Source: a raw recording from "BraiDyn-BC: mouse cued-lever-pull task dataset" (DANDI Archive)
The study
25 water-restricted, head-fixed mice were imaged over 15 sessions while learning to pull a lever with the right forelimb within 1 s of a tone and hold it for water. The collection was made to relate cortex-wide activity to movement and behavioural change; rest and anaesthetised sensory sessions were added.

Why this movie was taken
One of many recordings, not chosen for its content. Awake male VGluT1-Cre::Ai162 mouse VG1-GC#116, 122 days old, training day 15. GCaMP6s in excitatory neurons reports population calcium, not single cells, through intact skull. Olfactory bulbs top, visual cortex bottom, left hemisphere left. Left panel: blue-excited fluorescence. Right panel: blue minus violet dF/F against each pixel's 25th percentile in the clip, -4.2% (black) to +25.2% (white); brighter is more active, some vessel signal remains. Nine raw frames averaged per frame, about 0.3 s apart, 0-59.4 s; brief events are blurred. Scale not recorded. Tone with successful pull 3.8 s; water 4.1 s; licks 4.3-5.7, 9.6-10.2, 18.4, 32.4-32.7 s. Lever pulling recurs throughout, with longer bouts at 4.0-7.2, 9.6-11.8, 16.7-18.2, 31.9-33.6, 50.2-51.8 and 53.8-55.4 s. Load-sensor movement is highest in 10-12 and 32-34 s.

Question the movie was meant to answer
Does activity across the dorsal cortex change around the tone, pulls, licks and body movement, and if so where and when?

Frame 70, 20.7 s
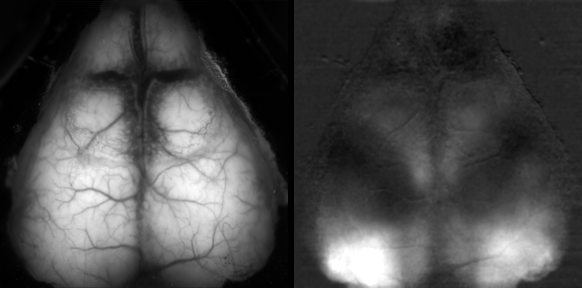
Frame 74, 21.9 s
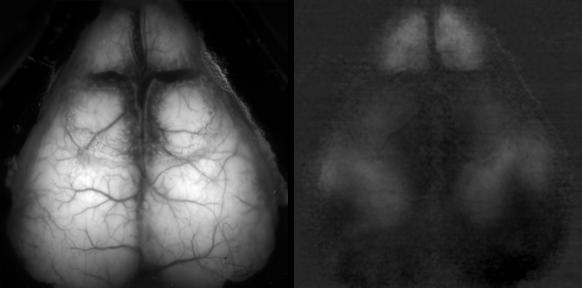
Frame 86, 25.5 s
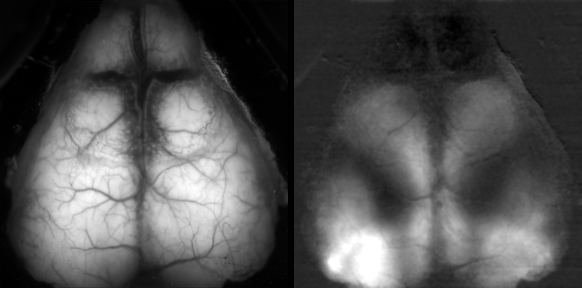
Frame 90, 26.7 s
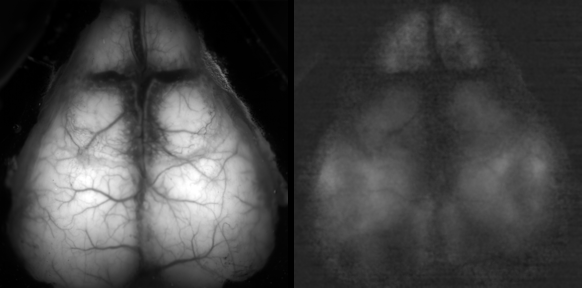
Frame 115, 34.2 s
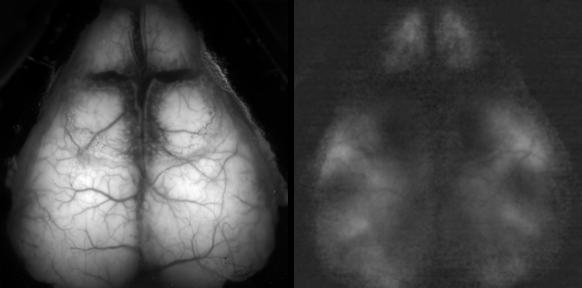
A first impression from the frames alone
Visual bursts and pulls run in near-regular trains of about 2.4 s. Seen in frames: strong visual bursts come at 20.7, 22.8, 25.5 and 27.9 s. A second train follows at 42.3, 44.1 (weaker), 46.5 and 48.9 s, with long stretches between that lack such bursts. From the listed lever times, pulls start at 21.3, 23.6, 26.0 and 28.5 s, intervals of only 2.3-2.5 s; 14.4 to 16.7 s and 42.6 to 45.0 s are similar. Inference: a slow arousal, breathing or motor-initiation rhythm may switch on for about 8 s and pace both cortex and lever, so the burst-pull link could be shared phase rather than a cause. The notes treat each cycle singly and do not report this regularity. There are few intervals and they were picked after the fact.

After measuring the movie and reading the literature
Visual bursts look rhythmic, but no rhythm shown
Four flashes of activity in a mouse's visual cortex and four lever pulls came about 2.4 seconds apart, but a claimed second train was irregular and the spacing over the whole minute was no more even than chance, although a single short rhythmic spell could have been missed.

The rhythm is not established, and the deciding test, intervals over the whole session with pupil, breathing and video, could not be run here. What follows rests on 59.4 s of a 30 min session.

Visual cortex does produce brief, strong, two-sided bursts that come in clusters. Four, at 20.7, 22.8, 25.5 and 27.9 s, alternate with four pulls at 21.3, 23.6, 26.0 and 28.5 s. That is one of the two claimed trains. The bursts are not image movement (shift at most 0.045 pixel) and appear in fluorescence.

The second train fails. A 15% burst at 41.1 s was left out; it is larger than the counted 46.5 s burst and comes 1.2 s before the next. The 44.1 s event is weak and left-sided. The gaps are then 1.2, 1.8, 2.4 and 2.4 s, and the pulls are 2.4, 1.9 and 3.3 s apart.

Across the minute, burst timing matches random placement (p = 0.44). That test finds two planted trains in 67-100% of runs, but a single four-burst train in only 22-59%, and the pull test finds a planted clock episode in only 10-61%. So the claim of repeated regular trains is rejected for this clip, while one brief rhythmic spell stays undecided. None of five other movies shows the period, under the same limit.

The pulls do not require a clock. Over 18 intervals the pause after a pull is unrelated to its length (r = 0.05), averaging 2.3 s with SD 0.7 s. Three intervals as close as those in train one arise in 18% of reshuffled sequences. Against this reading, pauses within train one do compensate for pull length, as a clock would make them, and one null gives p = 0.08. With three intervals, neither decides.

What is better supported is order. Seven of nine large bursts precede a pull by about 1 s or less, against three expected; by half-rise it is six of nine, p = 0.026. In the same mouse on day 2 it is four of five (p = 0.055, two beginning at pull onset); three other mice do not show it. These tests ignore clustering, and 12 of 19 pulls have no such burst. Why the bursts occur is untested: arousal, preparation, or eye and face movement.

The source passages read contain no interval analysis. PMC9671502 already describes 0.2-0.6 Hz activity around self-initiated pulls and warns that repeated stereotyped pulls probably enforce it. Nothing new is left beyond one suggestive eight-second episode.

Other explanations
1. Transient arousal or motor-initiation rhythm for about 8 s, pacing cortex and lever: about 10%. For: 4 bursts and 4 pulls alternate in train one, with compensating pauses. Against: train two fails, whole-clip tests null. Not excluded, because power for one episode is low.
2. A premotor or arousal event before pulls, without rhythm (compatible with the best explanation): 7 of 9 large bursts precede a pull within 1.05 s by peak time (p = 0.003-0.010), 6 of 9 by half-rise (p = 0.026). Against: 12 of 19 pulls lack one, lags run 0.45-1.7 s, and 3 other mice do not show it. These nulls do not keep the clustering of bursts and pulls, so significance may be inflated. Order is seen; cause is not.
3. Eye or face movements: about 3 saccades per minute and V1 responses to saccades with retinas silenced; the task ran in darkness. Possible for single bursts, untested.
4. Breathing: several per second in mice (established), far above 0.4 Hz; aliasing after 9-frame averaging is unlikely to give 15-20% bursts (inference). About 1%.
5. Motion, blood-flow or display artefact: about 3%; motion unrelated, bursts present in fluorescence and focal; violet channel not available alone.

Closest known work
PMC9671502 (opened) is nearest: head-fixed mice self-initiating lever pulls under widefield calcium imaging; pulls fall at narrow phases of slow oscillations; session-average peaks 0.2-0.6 Hz, single trials about 0.1-0.5 Hz; authors say oscillations are likely enforced by repetitive stereotyped pulls; limb power up to 10 times visual; inter-pull intervals plotted, with 3 s peaks in four of six mice from the task lockout. Same: slow activity around repeated pulls, range includes 0.42 Hz. Differs: trial-aligned, limb-dominated, no visual burst trains in the passages read. Left as new: only the single four-burst episode, not shown to be rhythmic.
PMC9534749 (opened): saccades drive V1 without retinal input; relevant to single bursts only.
PMC6510533 (abstract opening only): bilateral ongoing cortical fluctuations.
PMC12307678 (opened): source data.

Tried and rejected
Whole-clip autocorrelation; Rayleigh over 1.8-5 s; tightest three intervals (bursts p = 0.35 shuffle, 0.15 refractory; pulls 0.26, 0.08); longest equal run. Limb cortex autocorrelation has no 2.4 s peak (-0.06), only 0.13 at 3.3-3.6 s. Pull-length and pause test, and clock phase test. Single-episode power (a check returned nothing and was rerun). Planted trains used a simplified burst shape and assumed noise.
Data processing: 9-frame averaging gives 0.3 s steps, so each burst interval is uncertain by about 0.3 s and the 2.1-2.7 s spread cannot be resolved; pulls are listed to 0.1 s. The clip is 59.4 s of a 30 min session, so the stretch is doubly selected. Saturation clips three peaks, not their times. A fixed baseline per pixel cannot create the intervals (inference).

